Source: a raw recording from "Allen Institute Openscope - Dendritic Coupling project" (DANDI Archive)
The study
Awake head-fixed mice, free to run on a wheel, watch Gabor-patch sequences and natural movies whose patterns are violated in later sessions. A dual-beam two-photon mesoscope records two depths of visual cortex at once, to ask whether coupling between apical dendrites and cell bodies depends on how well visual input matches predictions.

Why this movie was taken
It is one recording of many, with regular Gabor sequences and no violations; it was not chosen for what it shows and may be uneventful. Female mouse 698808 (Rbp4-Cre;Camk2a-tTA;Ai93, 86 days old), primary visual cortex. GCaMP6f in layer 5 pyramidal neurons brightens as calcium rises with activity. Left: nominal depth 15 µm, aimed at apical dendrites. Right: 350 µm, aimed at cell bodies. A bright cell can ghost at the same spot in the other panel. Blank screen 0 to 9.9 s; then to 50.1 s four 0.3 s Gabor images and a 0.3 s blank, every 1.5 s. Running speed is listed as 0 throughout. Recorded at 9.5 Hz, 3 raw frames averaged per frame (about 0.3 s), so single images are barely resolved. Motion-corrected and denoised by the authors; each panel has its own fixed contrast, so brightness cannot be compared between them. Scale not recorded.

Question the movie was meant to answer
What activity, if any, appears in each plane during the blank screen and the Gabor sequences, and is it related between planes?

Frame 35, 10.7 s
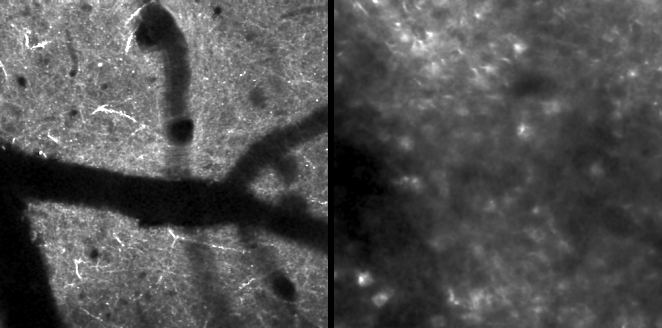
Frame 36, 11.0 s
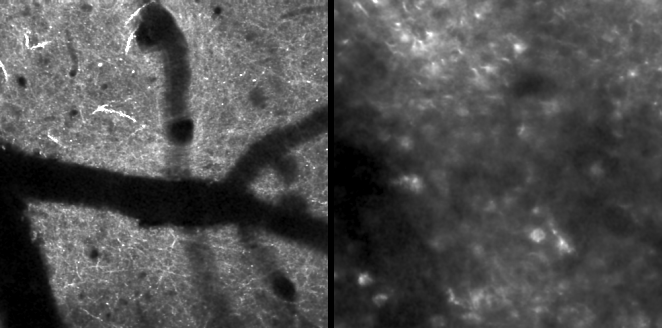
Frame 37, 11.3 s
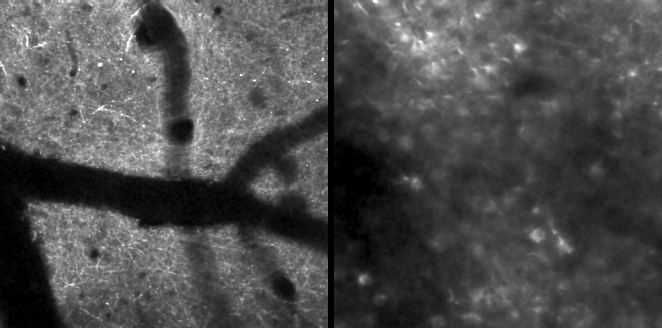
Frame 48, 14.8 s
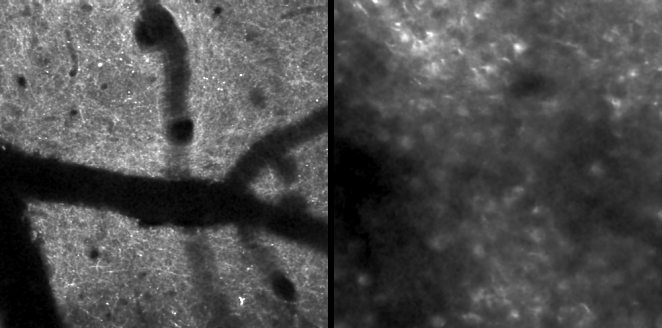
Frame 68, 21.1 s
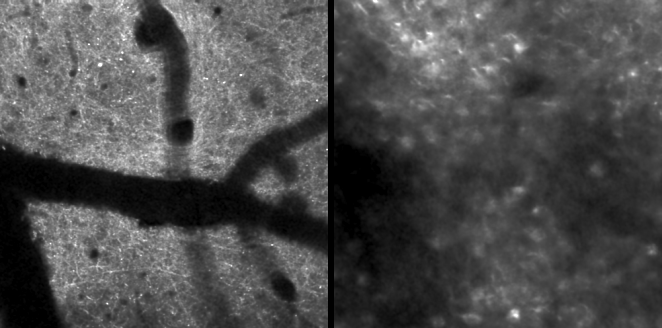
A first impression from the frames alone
Recurring tuft sets keep a fixed phase and order within the Gabor sequence. Seen: the straight branch is lit at 29.6 to 29.9 and 44.8 s, the curved set at 24.0 and 45.1 s, and the hooked set at 10.7, 19.9 and 24.3 s. With sequence onsets every 1.5 s from 9.9 s, these fall at about 0.2 to 0.5, 0.6 to 0.7 and 0.8 to 1.0 s. The order also holds within bursts: curved then hooked at 24.0 to 24.3 s, straight then curved at 44.8 to 45.1 s. Inference: each set may be one neuron's tuft preferring a successive image, so the apparent waves could be a readout of image order that succeeds only in some sequences. Recurrences are few, phases were compared after the fact, and 0.3 s frames are as long as one image.

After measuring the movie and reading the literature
Dendrite branches recur; image-order timing not shown
Three groups of dendrite branches each light up together two or three times while pictures repeat, but only two can be told apart by timing and seven events are too few to show that a group follows one picture or that the groups fire in a fixed order.

The deciding test, image identity across the full session at native rate, could not be run, and the tests that could were not significant where they address set identity: permuting the seven onsets gives p = 0.11, shuffling branches within bursts p = 0.17.

What is seen: in this stationary mouse the superficial plane is quiet during grey screen (4 rising pixels per frame, two small onsets) and bursts during Gabor sequences (137). Three of three named branch sets recur, in seven events: hook three times, curved and straight twice. Shapes match well for the hook (r 0.82-0.91 between events), moderately for straight (0.58-0.79) and variably for curved (0.34-0.76), whose late frames overlap other branches. Only 11 of 28 automatic clusters recur. Motion, repeated frames and crosstalk do not explain it. Hook and oblique best match the same deep site, as expected for one neuron, though few events make this tentative. Branches lighting together is known for layer 5 tufts (PMC6974354).

The timing claim weakens when every frame is used. The hook is already bright at 10.4 s and the curved branch at 44.8 s. Fitted phases are straight 0.40, 0.47; curved 0.45, 0.49; hook 0.67, 1.09, 1.04 s. Straight and curved are one phase, so 'straight then curved' fails in its only shared burst. 'Curved then hook' holds in its only one. The hook spreads over 0.42 s, more than one image, and a horizontal beaded branch has no fixed phase. Hook and oblique disagree by up to 0.2 s within a burst, a fair guide to timing error after three-frame averaging and denoising.

In favour, the hook is later than the others in all three events, and burst jitter gives p = 0.04. But a shared window of 0.35-1.1 s produces such tightness in 25% of simulations. Seven events would usually reveal a precise three-image code (97% power at 0.1 s jitter), but not a loose one or one with shared images (41-75%). Stimulus locking of the bursts themselves is unsettled: a hand-read test says p = 0.018, an automatic one p = 0.35, with a better period near 3.1 s.

None of two testable Gabor movies shows per-set phase consistency.

No source paper was found. The nearest, PMC10192216, used the predecessor stimulus and plots responsive ROIs aligned to sequences; image preference would be an ordinary extension. What would be new, tufts reading out image order, is untested, as are cause, eye position and arousal. The clip is 480 of 37,455 raw frames.

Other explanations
1) Each tuft prefers one image (the reader's reading), about 15%. For: straight and curved repeat within 0.07 and 0.04 s; two of three hook events agree within 0.05 s; the hook is later than both others in 3 of 3 events; jitter p = 0.04. Against: permutation p = 0.11, label-shuffle p = 0.17, hook spread 0.42 s, straight and curved share a phase, the beaded branch is spread. Power if true: 97% with three distinct images and 0.1 s jitter, 57% at 0.2 s; 41-75% if sets may share an image. So a precise three-image code is disfavoured; a sloppy or two-phase one is not excluded.
2) Ordered wave independent of stimulus, about 7%. For: bursts recruit branches frame by frame. Against: '145right' leads or trails 'upperright' by 0.02, 0.00 and 0.57 s, though these ROIs mix branches.
3) Arousal, whisking or eye movement driving bursts: running is listed as 0, pupil and face not available. Not excluded.
4) Data processing. Motion, repeated frames and crosstalk did not produce the recurrence. Three-frame averaging and the authors' temporal denoising can shift apparent onsets by a good part of an image, and could create or hide small lags. The clip is 480 of 37,455 raw frames chosen without regard to content; seven events from it may not represent the session.

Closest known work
Nearest: PMC10192216 (opened in passages). Same: 1.5 s A-B-C-D-G Gabor sequences, apical dendrites and somata; its Fig. 5 caption says it plots single-ROI traces to each sequence for consistently responsive ROIs. Differs: other mice, many more sequences, no tuft order within bursts in the passages read.
PMC10860604 (opened in passages): same stimulus, mean responses across the sequence. Patch positions fixed per session, orientations redrawn; tuning not measured.
PMC6974354 (opened in passages): V1 layer 5 tufts show widespread events (sibling r = 0.92), more with visual stimulation. Same: branches light together. Differs: sparse labelling, gratings, no sequence.
PMC7018721 (abstract only): sparse V1 populations represent images.
Left as new: only the untested idea of successive tufts reading out image order.

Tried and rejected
Automatic clusters: 11 of 28 have at least two events; phase consistency p = 0.054 on 35 pairs, not significant, and some clusters look mixed. Population locking by automatic onsets: left plane p = 0.35 here, 0.14, 0.12, 0.48 elsewhere; right plane 0.17 here, 0.03 in other6 (uncorrected, eight tests), 0.58, 0.49. The hand-read burst test (p = 0.018; 0.008 with small bursts) and the 0.2-1.0 s window (p = 0.05) are post hoc and not relied on. Power and deep-partner tests were added in a check. Corrected from my first draft: the blank has two small onsets, not one; curved-branch correlations go down to 0.34; testable movies are 2, not 3.

